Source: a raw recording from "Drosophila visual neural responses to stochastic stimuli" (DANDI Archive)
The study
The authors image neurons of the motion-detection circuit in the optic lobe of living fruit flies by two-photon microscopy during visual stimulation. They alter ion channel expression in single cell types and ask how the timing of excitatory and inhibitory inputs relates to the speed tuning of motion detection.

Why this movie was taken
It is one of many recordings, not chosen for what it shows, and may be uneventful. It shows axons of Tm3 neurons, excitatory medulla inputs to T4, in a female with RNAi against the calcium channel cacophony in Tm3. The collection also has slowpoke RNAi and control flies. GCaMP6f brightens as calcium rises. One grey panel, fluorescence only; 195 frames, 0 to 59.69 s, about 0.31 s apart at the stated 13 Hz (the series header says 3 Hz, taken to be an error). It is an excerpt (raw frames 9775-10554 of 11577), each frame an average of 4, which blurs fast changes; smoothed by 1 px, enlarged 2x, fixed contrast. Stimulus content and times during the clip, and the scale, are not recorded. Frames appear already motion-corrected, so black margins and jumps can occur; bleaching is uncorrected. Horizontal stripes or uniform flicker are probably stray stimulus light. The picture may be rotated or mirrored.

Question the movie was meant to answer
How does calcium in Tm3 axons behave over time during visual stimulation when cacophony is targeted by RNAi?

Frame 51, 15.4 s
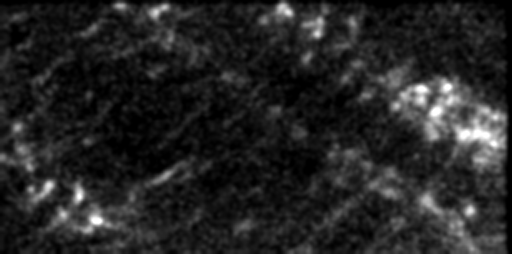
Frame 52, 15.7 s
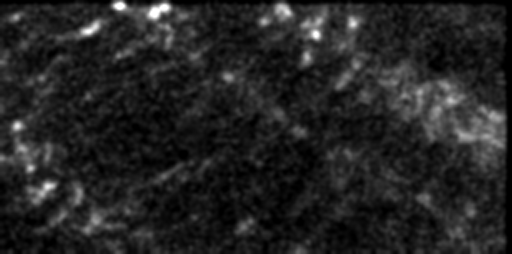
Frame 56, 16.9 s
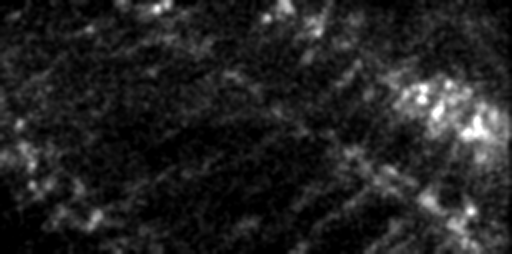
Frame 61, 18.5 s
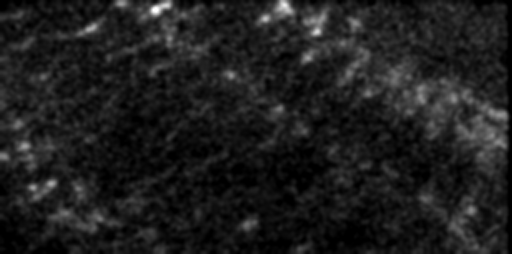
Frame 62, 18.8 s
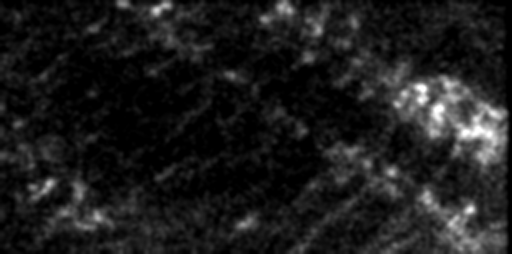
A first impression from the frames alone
One set of Tm3 axons loads calcium late in steady light, just before flicker, in some cycles only. Seen: these swellings and their shaft load strongly at about 13.8, 23.4-23.7 and 44.3 s, within roughly a second before flicker returns at 14.5, 24.6 and 44.6 s. No comparable load precedes the onsets at 34.5 or 54.5 s. The main row is near rest each time. Known: Tm3 should follow local brightening, so a load with no visible stimulus change is unexpected. Inference: the 'steady' half of the cycle may contain a local or moving feature that reaches only these columns and differs between cycles. Internal drive locked loosely to the cycle, or labelled cells other than Tm3, are alternatives. Three of six cycles is too few to claim anticipation.

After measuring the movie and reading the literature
One fly visual nerve ending fires between flickers
In one fly, a small patch of nerve endings and its connecting fibre filled with calcium shortly before the flicker in three of six stimulus cycles and hardly reacted to the flicker in the other three, but without the stimulus log the cause and the meaning of the timing are unknown.

The tests that would decide the cause could not be run: there is no stimulus log, no darkness recording, no receptive-field map, and only six cycles of the full recording. The source paper could not be opened, and its record says nothing about this.

What is seen is solid. In this cacophony-RNAi fly most Tm3 processes brighten in one half of a 10 s cycle and rest in the other. One patch at the lower left, several swellings on one oblique shaft, instead fills with calcium just before flicker in 3 of 6 cycles, peaking at 13.85, 23.4 and 44.3 s. Its late-steady z is 5.5, 6.0 and 6.9 in those cycles and -0.1 to 0.3 in the others, while a control blob and the main row stay near zero. Six of six sampled points in the patch agree. Shifts are small and no frames repeat. Averaging four frames and smoothing by one pixel blur onsets by about 0.3 s, but cannot make loads of several seconds in one arbor. Contrast clipping makes the amplitudes minima. The excerpt shows only six cycles, so an apparent phase pattern could come from where it was cut.

Two measurements change the reading. In the three cycles without a load, the patch hardly responds to flicker (z -0.1, 0.6, 0.0), while top-left swellings reach 8-10. And in 3 of 3 loads the signal continues past onset with a second bout, fading by about 2.5 s. The correlated pixels form one arbor on one shaft, so one or a few neurons is my inference; that they are Tm3 is untested. An adjacent swelling joins clearly only at 44.3 s and responds to flicker in some cycles.

The timing evidence is mixed. Randomly re-placed bouts are as phase-locked in 0.6% of runs, which counts against chance, though it is uncorrected for choosing this patch. Circular shifting gives P 0.09, and peak-spacing tests 0.013 to 0.09. Weaker steady-half transients at other phases exist elsewhere.

It repeats in 0 of 4 testable flies, where loads of dF/F 2 would be found in 75/97 to 67/67 spots. The control fly was not testable, so no effect of cacophony can be claimed.

I favour irregular intrinsic bouts (about 50%), then a local visual feature (22%) or an off-target cell (15%); entrainment gets about 6%. The nearest paper opened, PMC3012687, shows intrinsic modulation of whole optic-lobe output. What would be left as new is its appearance in a single arbor, pending the stimulus log.

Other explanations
1. Local or moving visual feature late in the cycle that reaches only this receptive field: about 22%. For: the phase clustering, unknown stimulus content, and different spots dominating different cycles. Against: the main row and top swellings do not load with it, no stray-light rise accompanies it, and 0 of 4 testable flies show steady-half loads although loads of this size would be detected; their fields may look elsewhere.
2. A labelled non-Tm3 neuron with other tuning: about 15%. For: poor flicker response and a shaft that does not visibly join the main row. Against: shape and orientation match neighbours; no anatomy.
3. Cycle-locked anticipation or entrainment: about 6%. For: phase P 0.006 uncorrected. Against: absent in 3 of 6 cycles, loads outlast onset, 0 of 4 testable flies.
4. Delayed OFF or rebound response to the end of flicker: about 5%. Against: latency of 3-4 s and 3 of 6 cycles only. For: would give a fixed phase.
5. Motion, focus, stray light or processing: about 2%.
A cacophony effect cannot be claimed: 1 of 3 cacophony-RNAi flies shows it and the control fly was not testable.

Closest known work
Nearest opened: PMC3012687 (passages read). Intrinsic activity modulates optic-lobe output in tethered Drosophila while visual input is unchanged. Same: optic-lobe activity not set by the stimulus alone. Differs: LFP and spikes of whole lobes during choice. Left as new: a local, several-second calcium load in one presumed Tm3 arbor that barely follows flicker, if it is intrinsic, which is untested.
- PMC7485980 (passages read): serotonin gives a gradual calcium rise in L2 terminals under constant low luminance. Differs in cell type, drug and slow time course.
- PMC6338461 (passages read): connectome; Tm3 as T4 input pooling more than one column. No activity.
- PMC12094227 (abstract in a check, not opened): mouse visual-cortex firing ramps between images and through omissions. Different animal and trained task.
Searches covered open titles and abstracts only, so absence from print is not established.

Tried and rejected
- Drift and splice checks: negative.
- Stray-light proxy: no rise at the loads.
- Same-column partner in the upper row: none in the correlation map.
- Local-event detector on five other movies: no comparable event; in the main movie it found the 23.4 and 43.7 s events, and the 13.8 s event fell at its phase-window edge.
- Injection test: detector has power in four other movies.
- Phase nulls: P 0.006, 0.013, 0.025, 0.09 and 0.09, depending on the test; not consistent enough to claim locking or to reject it.
- Assuming identical stimulus timing between flies from raw frame numbers: onset phases agree only roughly, not used.
- Control-fly phase: ambiguous, not used.
- Source Methods: not readable.
- Final search refused at the limit.

